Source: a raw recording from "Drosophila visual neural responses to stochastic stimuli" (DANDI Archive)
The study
The authors image neurons of the motion-detection circuit in the optic lobe of living fruit flies by two-photon microscopy while the flies view visual stimuli. They alter ion channel expression in single cell types to ask how the timing of the inputs sets the speed tuning of motion detection.

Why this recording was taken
It is one of many, from control and manipulated flies. This female carries RNAi against the calcium channel cacophony in CT1, an inhibitory amacrine cell that provides input to the direction-selective T4 cells. CT1 expresses GCaMP6f (brighter when calcium rises; excitation 930 nm). One fluorescence panel, no structures labelled. The clip lasts 59.69 s (195 frames, about 0.31 s apart), from raw frames 5069-5848 of 11577, 4 averaged per frame, so faster changes are blurred. Times assume 13 Hz; a series header says 3 Hz, taken to be an error. Lightly smoothed, fixed contrast, enlarged 2x. Stored frames appear already motion-corrected, so jumps or black margins may occur; bleaching is uncorrected. Stripes or uniform flicker are probably stray stimulus light. The scale, orientation and stimuli shown during this clip are not known. The excerpt was not chosen for its content and may be uneventful.

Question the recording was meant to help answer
How does calcium in CT1 vary over time during visual stimulation when cacophony is targeted by RNAi, compared with control flies?

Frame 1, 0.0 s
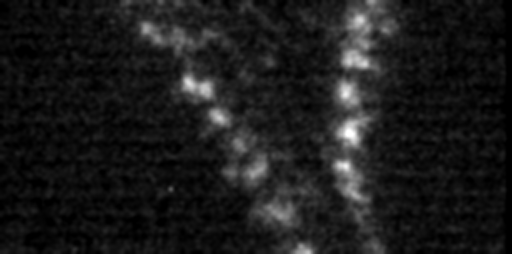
CT1 is a single wide-field amacrine cell per optic lobe, and the two converging rows of GCaMP6f-bright spots are probably its terminals in medulla layer 10 and lobula layer 1, where it contacts T4 and T5 dendrites respectively. With no labels or known orientation, I can't say which row is which. The spots repeat along each row, as expected of a cell that places one terminal in each retinotopic column, and the space between the rows is nearly dark, since only thin neurites link them.

Other work shows that these terminals are electrically well isolated, so each responds to local contrast almost like a separate small neuron, driven mainly by Mi1 in the medulla and Tm9 in the lobula. CT1 is GABAergic, and its inhibition helps T4 cells reject motion in the wrong direction. Cacophony, the pore-forming subunit of a voltage-gated calcium channel, probably turns depolarisation into calcium entry here; the RNAi asks how losing it alters the size and timing of that signal.

At this moment most terminals in the straighter row and a few in the slanted row are brightest. One frame cannot separate calcium from indicator amount, terminal size or focus, so whether CT1 is resting or responding remains open.

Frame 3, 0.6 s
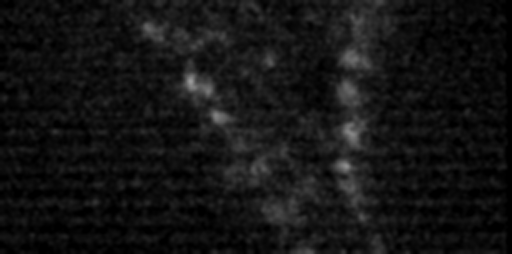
CT1's visible terminals lose about half their fluorescence in both rows by 0.6 s, either because calcium falls or because the brain moves in depth, and these frames do not separate the two. The dimming is modest by 0.3 s, then steep: the straighter row keeps about 40% of its starting signal and the slanted row about half. The straighter row loses most at its end farthest from the other row, which keeps under a third, while a pair of terminals in the slanted row holds up better. A fall over a few hundred milliseconds would fit voltage-gated channels closing as excitatory drive drops, with pumps and buffers clearing calcium and GCaMP6f releasing it with some lag.

The shared direction is notable. In other work, CT1's medulla terminals respond to light increments and its lobula terminals to decrements (PMC7069908), so one uniform luminance step should push the rows apart. Both may be relaxing after a patterned stimulus, or the tissue may have shifted in depth, which the uneven loss along the rows would also fit. The faint spot between the rows keeps its brightness, so the whole image has not simply been dimmed. The RNAi's effect needs controls.

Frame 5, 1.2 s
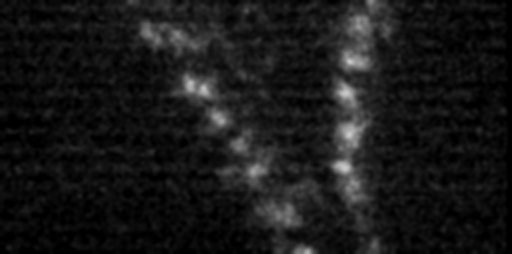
The two rows of CT1 terminals brighten again together, probably because the brain returns toward its earlier depth, although calcium entry remains possible. The terminals dim slightly further by 0.9 s, to about a third of their starting signal in the straighter row and under half in the slanted row. Nearly all then brighten within one 0.3 s step, back to about 80-90%. Those in the slanted row nearest the other row, blurred at 0.6 s, look like compact spots again.

A return in both rows at once fits tissue movement better than a single luminance change, which should drive ON and OFF terminals oppositely. Fly brains often move this way when muscles in the head contract or the animal struggles, and in-plane motion correction cannot undo it. The shape of the terminals is weak evidence, however: most of the pattern survives the dimming, and the faint spot between the rows fades only slightly at 1.2 s, close to its usual fluctuation. A real calcium rise could be included, since channels open in milliseconds and GCaMP6f can rise within this step. Terminals changing independently would be stronger evidence.

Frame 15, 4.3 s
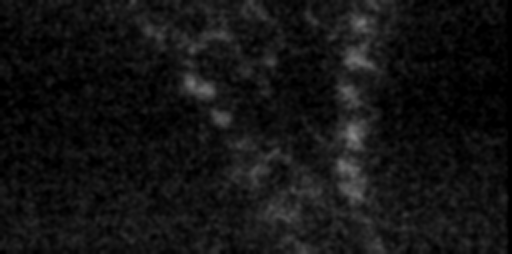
CT1's terminals hold a fairly steady signal for about 2.5 s, then both rows fall to about 40% between 3.7 and 4.3 s, probably because the brain moves in depth again, though a shared calcium fall isn't excluded. The slanted row's terminals nearest the other row become faint patches. Thin curved processes, probably CT1 neurites, and the faint spot between the rows stand out more, but mainly because they keep their brightness while the terminals dim. That rules out a general loss of excitation light and leaves two readings: terminals leaving focus, or calcium falling in terminals but not in neurites. The same terminal pair survives better than most, as at 0.6 s, which fits the tissue reaching a similar depth.

The better calcium candidate is earlier. At about 1.5 s the stray light changes from fine stripes to an unsteady haze, probably as the display changes. From then until 3.7 s the straighter row runs 5-10% brighter while the slanted row slips slightly. Isolated terminals with different inputs could respond to a stimulus in this way, but so could a slight tilt. A single instance cannot decide, nor be attributed to reduced cacophony.

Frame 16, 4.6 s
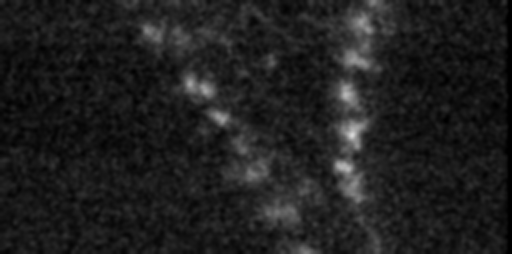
CT1's terminals partly recover in both rows within one 0.3 s step, from about 40% to about two-thirds of their usual signal, probably because the brain is moving back toward its earlier depth. Terminals of the straighter row regain compact, bright cores, and the slanted row's fragmented end gathers into broader spots. The curved process near the slanted row's far end fades in this frame, which calcium entry into terminals would not explain, but a single-frame dip in so thin a structure is weak evidence. The return is incomplete: the spot between the rows persists, and a thin process, probably a CT1 neurite, shows beyond the end of the straighter row.

The dark tissue around the terminals also brightens, by about half, probably from stray stimulus light, which adds a little to every terminal without any calcium change. If so, the display may have just brightened, and a true response in the ON-driven medulla terminals could be mixed in. The two rows recover by the same proportion and give no sign of it, so this step says little about calcium entry under reduced cacophony.

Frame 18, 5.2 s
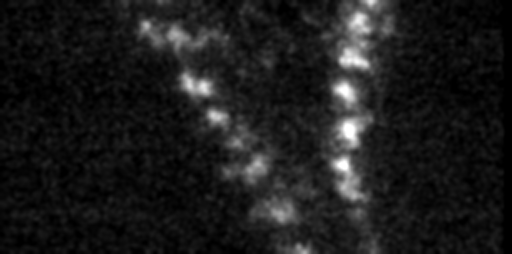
CT1's terminals brighten in both rows over the two steps to 5.2 s and overshoot the level they held before the dimming, so calcium may be rising on top of the tissue's return to focus. The gain is nearly proportional: the straighter row goes from about 67% to 119% of its usual signal, and the slanted row from about 65% to 112%. The straighter row looks more affected because its terminals were brighter to begin with. Its middle terminals largely keep their outlines, as expected if calcium enters terminals already in focus. The surrounding dark tissue dims meanwhile, so stray light cannot explain the gain.

Movement still contributes: the slanted row's far end gains clearer terminals, and the thin process beyond the straighter row loses definition. A depth slightly better than before the dimming would also produce an overshoot shared by both rows. One luminance step should instead separate ON-driven medulla terminals from OFF-driven lobula terminals, so the shared gain is a poor match to a simple flash response. If calcium is entering, residual cacophony or other calcium channels could carry it, but knockdown strength can't be judged here.

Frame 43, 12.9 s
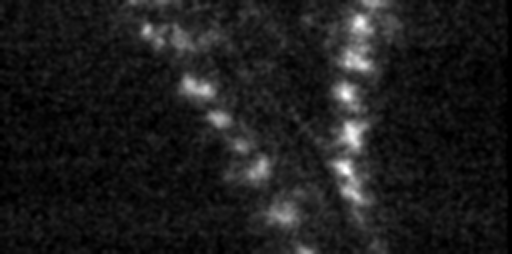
CT1's terminals lose the overshoot they had at 5.2 s and settle, in both rows, so any calcium gained there probably clears. Both rows stay about 15% high until roughly 6.2 s and are back near their usual level by about 7 s; through 12.9 s they then remain nearly steady. Unlike the drop near 4.3 s, this decline leaves the terminals in place and recognisable, which is compatible with reduced calcium entry plus clearance, although a small return in depth would also affect both rows.

The fall in the straighter row coincides with a change in stray light at about 6.5 s, from unsteady haze to steady stripes, so the end of a stimulus may contribute. Average stray light does not fall and cannot explain the loss. When haze returns near 11.7 s, the straighter row gains only a few percent, too little to call a response by itself.

The bright pair in the slanted row dims by 7.7 s and recovers by 9.2 s while most of the straighter row stays lower, which hints at independent local inputs but is small. Without controls none of this can be credited to cacophony loss.

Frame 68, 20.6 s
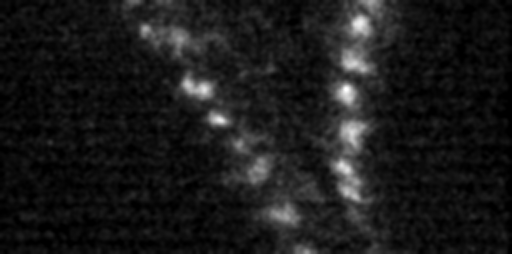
CT1's straighter row falls slightly while the slanted row stays level, which may be a small calcium change tied to the display. From about 16.9 s the stray light turns from unsteady haze to steady stripes, and after that the straighter row averages about 5% lower than before, with all but one of its terminals taking part. The slanted row changes by about 1%. Average stray light is the same in both periods and was not what fell. At 6.5 s the straighter row also dropped when stripes appeared, but then the slanted row dropped with it. If calcium is involved, entry into one set of terminals would be lower during the steadier display; a slight tilt of the tissue could imitate this.

Otherwise, fluorescence is nearly constant, so average calcium entry and clearance stay roughly balanced, although swings faster than the 0.3 s averaging would be missed.

One middle terminal of the straighter row keeps its level while the next one toward the convergence is dimmer at 19.4 and 20.6 s. Electrically isolated terminals could diverge this way, but small depth changes could too. A cacophony effect cannot be judged without control flies.

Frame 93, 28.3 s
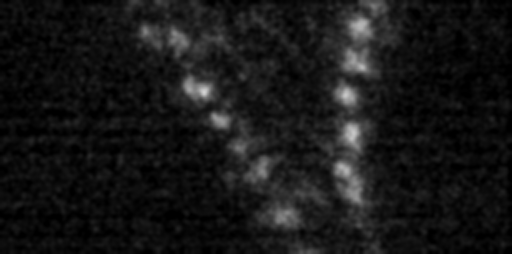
CT1's calcium probably rises slightly in the straighter row from about 22 s, just after the stray light changes from steady stripes back to an unsteady haze. Within half a second that row climbs from about 96% to 102-104% of its usual signal, peaks near 111% at 23.7 s and stays mostly above 103% until about 27.1 s, when stripes return. The slanted row shows no matching step. The middle terminal that was dim from about 18.5 to 21.5 s is among those that gain. This repeats, in the opposite direction, the small fall near 16.9 s, and average stray light is equal in the two states, so a weak stimulus-linked response in one set of terminals is now a better explanation than chance. A tilt locked to the stimulus isn't excluded.

Both rows then dim together by 28.3 s, to about 80-87%. The terminals mostly keep their places and outlines, so the cause could be a calcium fall, a small shift in depth, or both. Bleaching should be more gradual, and stray light has not fallen enough to explain it. Whether reduced cacophony shapes the earlier rise needs controls.

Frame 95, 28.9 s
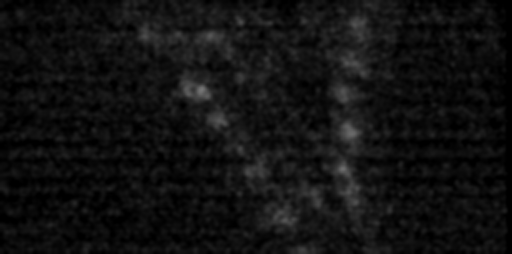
CT1's terminals dim steeply in both rows, more likely because the brain moves out of the focal plane than because calcium falls everywhere, although these frames do not exclude a calcium fall. The loss takes two steps, at 28.6 and 28.9 s, and leaves the straighter row at about 31% and the slanted row at about 38% of their usual signal. At the slanted row's far end, separate terminals give way to a faint process, probably a CT1 neurite. It stands out because it keeps its brightness while the terminals dim, so it has not newly come into view. Sideways displacement is clear at 28.6 s, when motion correction leaves a margin, yet it has gone by 28.9 s, when dimming is deepest. Stray-light stripes persist, so lost background cannot account for the drop.

The bright pair again survives relatively well, and the straighter row's end farthest from the other row fades most, as at 0.6 s. That repeat suggests a similar displacement, and the dimming at 28.3 s was probably its beginning. Closing calcium channels and clearance could produce a fall this fast, since GCaMP6f decays within a few hundred milliseconds.

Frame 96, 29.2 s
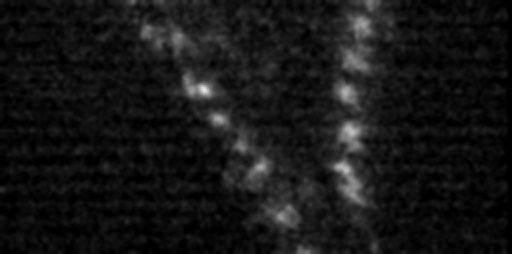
CT1's terminals brighten in both rows within one 0.3 s step, probably because the brain is springing back toward its earlier depth. The straighter row returns to about 71% of its usual signal and the slanted row to about 82%, so the recovery is not yet complete. At the slanted row's far end, the faint process resolves into separate terminals again. In the straighter row, blurred terminals regain bright, defined cores, including the end that had faded most, which still lags behind the rest.

The structure between the rows near their convergence brightens too and does not vanish, so it gives no separate sign of movement. What favours movement is that terminals of both rows recover together, in the reverse of the order in which they faded. Calcium entry through residual cacophony or other channels may contribute, because GCaMP6f rises fast enough for this step. Since both rows recover together, as at 1.2 and 4.6 s, and ON and OFF terminals should not do so after one luminance change, this step reveals little about how cacophony loss affects calcium timing.

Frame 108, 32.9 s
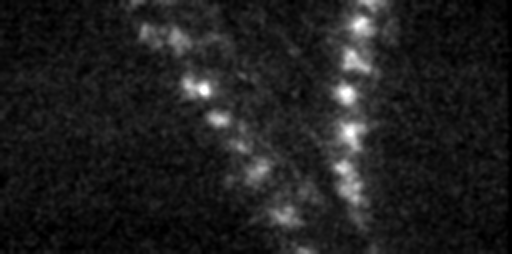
CT1's terminals finish rebounding by 29.5 s, dim briefly again, and then the straighter row probably gains some calcium. At 29.8-30.2 s both rows lose about a tenth while the tissue is displaced sideways, so that second dip is mostly movement; they recover by 30.8 s. Compared with the first rebound, the straighter row then rises from about 92% at 29.5 s to 103-105% by 32.9 s, whereas the slanted row stays near its rebound level. That bias recalls 1.8 s and the rise after 21.8 s, and makes this a better calcium candidate than the abrupt recovery both rows shared.

The rise isn't uniform: one middle terminal is already back by 30.5 s, while its neighbour farther from the convergence keeps gaining until about 32.3 s, as isolated terminals with different inputs could. Tissue still settling or tilting could do the same, since some outlines also sharpen.

Stripes of stray light give way to an even haze near 32.0 s, perhaps as the display changes. Most of the rise comes before that, so the change can't have triggered it, although it may help hold the row up. A role for reduced cacophony remains untestable here.

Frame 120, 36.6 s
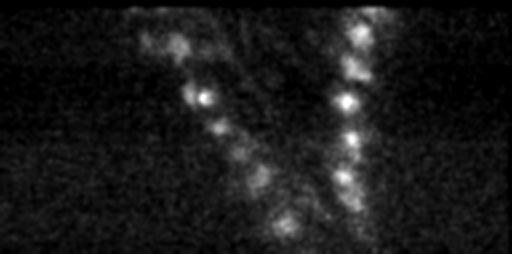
CT1's straighter-row terminals hold most of the signal they had gained by 32.9 s, so calcium there, if it did rise, has settled into a plateau rather than decaying as a brief response would. GCaMP6f usually fades within about a second once entry stops, so a plateau this long would need continuing entry to balance clearance. It coincides with another period of unsteady haze in the stray light, the state in which this row was brighter before. A stable change in depth would look the same.

From about 35.7 s the brain moves again, first one way along the straighter row and then the other: terminals in both rows smear, the slanted row briefly loses about a tenth, and by 36.6 s its pair separates clearly once more, while a margin left by motion correction shows the displacement. One middle terminal of the straighter row also looks narrower. The slanted row's terminals between the pair and the convergence end fainter and more diffuse, which fits slight defocus better than a local calcium fall.

The haze fluctuates from frame to frame without matching changes in either row, so fast responses, and the effect of reduced cacophony, remain unresolved.

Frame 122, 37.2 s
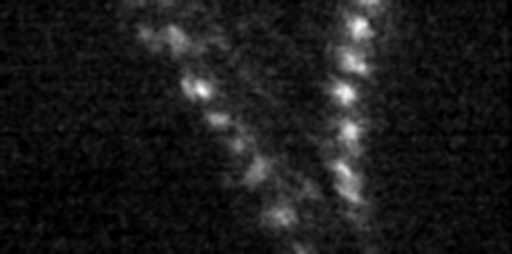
The brain is still moving, and this probably explains most of the modest loss of peak signal in CT1's straighter row. Both rows shift together along the straighter row's length, and the margin left by motion correction disappears. Another terminal enters view at the slanted row's convergent end. Meanwhile several terminals change shape: near the straighter row's convergent end, the compact core seen at 36.6 s becomes an oblique streak by 37.2 s, and the slanted row's bright pair partly merges. The streak resembles the shape these terminals had at 36.0-36.3 s, before the displacement, so the tissue is more likely returning to its earlier depth or tilt than being smeared by motion. Calcium clearance should dim a terminal without reshaping it.

Terminals farther from the convergence stay bright, so calcium has not clearly collapsed across the row, and the plateau described at 36.6 s may persist. The haze that lay over the convergent half also gives way to stripes. A small local calcium fall remains possible, but this step says nothing secure about reduced cacophony.

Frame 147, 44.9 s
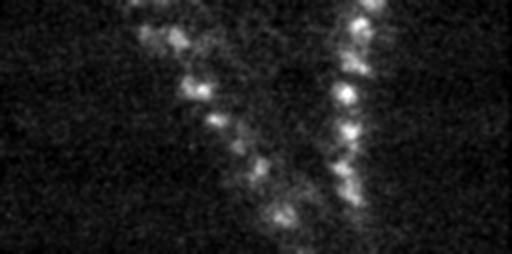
CT1's terminals hold a nearly steady signal in both rows for these 7.7 s, so average calcium entry and clearance probably stay balanced. In the straighter row, the middle terminals remain bright throughout, extending the plateau noted at 36.6 s, although a stable focal depth with unchanging calcium would look the same.

The oblique streak near the convergence persists through 43.7 s and partly divides into a core and a fainter patch by 44.9 s, so the tissue probably stays near one depth and tilt for most of this time. The core dims at 43.7 s and returns by 44.9 s, too briefly to call a calcium event. Likewise, one small slanted-row terminal sharpens at 41.2 s beside a thin process, probably a CT1 neurite, and both soon blur, which favours a depth change.

Striped stray light gives way to unsteady haze at about 42.2 s. This time the straighter row does not gain on average, unlike after 21.8 s, so a link between its calcium and the display is weakened or at least not constant. Cacophony's role stays untested.

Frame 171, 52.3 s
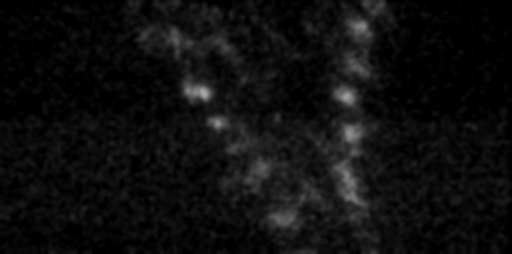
CT1's calcium probably sags in the straighter row before both rows dim abruptly. After the stray light turns to steady stripes near 47.4 s, that row slides from about 105% to about 90% of its usual signal by 50.5-51.1 s, while the slanted row stays near 100-104%. Most of its terminals take part, though the round middle one holds its level. Average stray light is unchanged, so lower calcium entry during the steadier display fits, as after 16.9 s; slow tilt could also do it.

From 52.0 s both rows fall, to about half by 52.3 s, most likely through movement in depth, perhaps with some calcium loss. At the slanted row's far end, the terminals weaken while a thin curved process, probably a CT1 neurite, keeps its brightness and so stands out. The slanted row's bright pair again survives well, as at 4.3 and 28.9 s. The terminals largely keep their shapes and no sideways shift is evident, so this dip carries less direct evidence of movement than the one near 28.6 s. The stray light changes to haze at the same moment, but earlier changes of that kind brought no such dip, so a visual response is unlikely.

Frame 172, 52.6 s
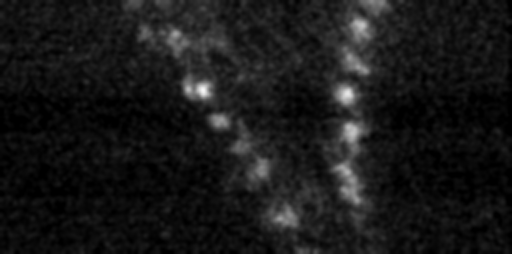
CT1's terminals brighten in both rows within one 0.3 s step, from about half to roughly 80% of their usual signal, probably because the brain is moving back toward its earlier depth. Terminals also regain form: at the slanted row's far end, a diffuse process gives way to compact spots, and the bright pair separates again. The faint structure between the rows near their convergence keeps its brightness and only looks weaker beside the recovered terminals, so it does not help to separate movement from calcium.

Calcium may add to the gain. The straighter row's middle terminals brighten almost in place, and they do so where stray light stays weak or falls, so added background cannot explain them. Yet the brightest also becomes rounder, as better focus would make it. A fall so quickly reversed in both rows probably wasn't a lasting loss of calcium, and this rebound is poor evidence about how cacophony knockdown affects entry.

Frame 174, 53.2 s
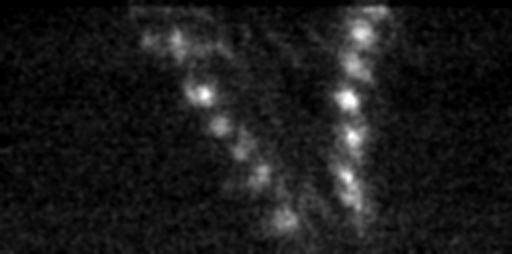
CT1's terminals finish recovering in both rows by 52.9 s, before the brain shifts again and makes further change hard to read. The straighter row rises from about 77% to 105% and the slanted row from about 85% to 106%, so nearly every terminal gains and the step gives no clear sign of calcium rising in one row alone. The round middle terminal of the straighter row ends brightest, above its level before the dip. Continued return to focus is the simplest cause, because some outlines also sharpen; calcium re-entry shared by all terminals remains possible.

By 53.2 s both rows have moved together along the straighter row's length, leaving a motion-correction margin and carrying a terminal out of view at the slanted row's convergent end. The slanted row's bright pair partly merges, while a thin process, probably a CT1 neurite, becomes clearer beyond the straighter row's convergent end. In the straighter row, one terminal broadens and dims while the middle one stays bright and its neighbour toward the convergence becomes more compact. Such mixed reshaping favours a depth change or tilt over calcium clearance, and nothing here can be linked to cacophony loss.

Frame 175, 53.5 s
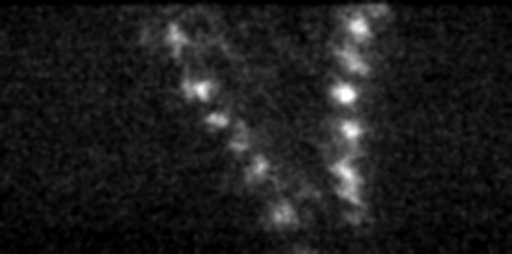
The brain is springing back from the displacement at 53.2 s, and CT1's calcium shows no clear row-wide change. Both rows shift together toward their far ends, the motion-correction margin narrows, and the slanted row's lost terminal begins to re-enter view at the convergent end. The straighter row's average signal is unchanged, and the slanted row loses about 5%.

Individual terminals change in different directions. In the straighter row, the round middle terminal keeps its signal, while nearer the convergence a compact core spreads into an oblique streak. That streak resembles the shape seen at 37.2 s, so the tissue may be near a similar depth or tilt. The thin process beyond the row gives way to a faint patch, the slanted row's pair partly separates, and one far-end terminal loses about a third of its signal.

Isolated terminals could gain and lose calcium separately, but reshaping this widespread fits a changed focal plane better. The far-end loss comes with movement and is therefore only a weak calcium candidate, and it says nothing secure about cacophony loss.

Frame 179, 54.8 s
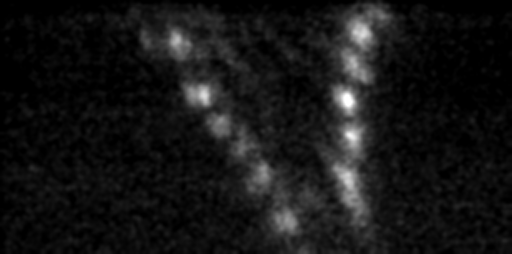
CT1's calcium shows no clear row-wide change, because the brain keeps moving and the small losses of signal follow it. At 53.8 s the tissue overshoots its resting place toward the rows' far ends, and the slanted row briefly falls to about 80% while the straighter row stays near 96%; both recover by 54.5 s. Meanwhile the motion-correction margin disappears and the oblique streak near the straighter row's convergent end resolves into a core and a fainter patch, much as at 44.9 s. This suggests that the tissue has returned close to that earlier depth. The round middle terminal stays bright throughout.

By 54.8 s both rows shift toward the convergence, as at 53.2 s, and the margin returns. The core and patch merge into one dimmer, elongated streak, and the small slanted-row terminal beside the bright pair broadens, while the far-end terminal becomes more compact. Such opposite reshaping fits a changed depth or tilt. Because the slanted row dips with movement, a difference between the rows is not by itself proof of calcium, and none of these losses need mean clearance or a cacophony effect.

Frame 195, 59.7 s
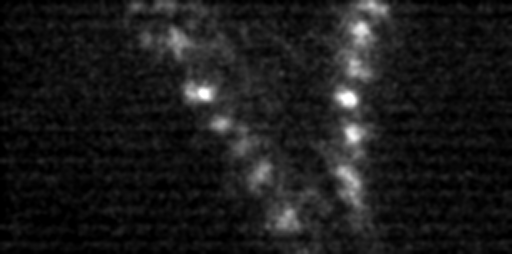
CT1's terminals settle after the displacement that lasted until 55.4 s, and their signal then rises and falls slightly in both rows. As the brain springs back by 55.7 s, both rows shift toward their far ends and the motion-correction margin disappears. The straighter row's merged streak regains a core and patch, while the slanted row's compact far-end terminal spreads beside a thin process, probably a CT1 neurite, which supports the depth or tilt reading.

Both rows then run about 5% high near 56.9-57.2 s and drop back by 57.8 s, as striped stray light returns at 57.2 s. Less calcium entry at the change of display could contribute, but a shared change also fits slight movement. Another displacement at 58.8 s, as large as the one at 55.1 s, blurs several terminals and largely reverses by 59.4 s, with little dimming. So sideways movement alone does not produce deep dips.

The best local calcium candidate is one member of the slanted row's bright pair, strong again at the end, but its sharper outline also fits better focus. The clip ends with no large, isolated transient, and without controls that cannot be credited to reduced cacophony.

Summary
CT1 is a wide-field GABAergic amacrine cell that contacts T4 and T5 through nearly isolated columnar terminals. Local excitation should open voltage-gated calcium channels, including cacophony, and GCaMP6f reports the resulting calcium. The two rows are probably CT1's medulla and lobula terminals, although which is which is unknown.

Over the minute, the terminals held mostly steady fluorescence, broken by four deep dips shared by both rows, lowest at 0.9, 4.3, 28.9 and 52.3 s, when they kept about 30-55% of their signal. Each recovered nearly fully in about 0.6 s. Movement in depth is the likeliest cause, but a shared calcium fall is not excluded: thin processes stood out because some kept their brightness as the terminals dimmed, and none newly appeared. Sideways displacements at 36.6, 53.2, 55.1 and 58.8 s caused little dimming. A gain after 4.9 s was shared by both rows.

A fainter pattern repeats. Stray light alternates about every 5 s between steady stripes and unsteady haze, probably two states of the display. The straighter row averages about 4% brighter during haze; the slanted row shows no clear change. Several terminals also drift in opposite directions over the minute, so comparison with the start is limited.

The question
This movie does not answer the comparison with controls, but it gives a little more than a flat trace. The straighter row was brighter in each of the six haze periods sampled than in the stripes that followed, all six of its terminals shared the direction, and the effect survives allowance for sideways position. The frames after 21.8 s and from 47.4 to 51.1 s show it best, although no gain followed the change at 42.2 s. It is probably a small stimulus-linked calcium change, but the stimulus is unknown and a tilt locked to it is possible. No response to individual haze fluctuations was found, and averaging would hide fast ones. A brief dip to about half also occurs in one control fly, so such dips are not a mark of cacophony loss. An answer needs stimulus-aligned traces from individual terminals in several RNAi and control flies, with movement corrected.

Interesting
1. Only the straighter row followed the 5 s alternation. ON medulla and OFF lobula terminals (PMC7069908) may differ in their drive or in the calcium channels that remain. Confidence is moderate that the pattern is real, low about its cause. Test with the stimulus log, ON and OFF flashes and a calcium-insensitive red marker in CT1.

2. The four deep dips fell and recovered over roughly half a second to a second, in both rows, and did not keep step with the display. Brief muscle contractions, such as proboscis movements, may push the brain and then release it; a calcium fall tied to the fly's state is the rival. Confidence in movement is moderate. Test by filming the fly, immobilising the proboscis and adding a red marker.

3. The slanted row's bright pair repeatedly survived dimming well, while the straighter row's end farthest from the convergence faded most in the dips near 0.9 and 28.9 s. Terminals may extend to different depths, contain more indicator or hold higher resting calcium. Confidence is low. Test with z-stacks and a calcium-insensitive reference or fluorescence-lifetime calcium sensor.

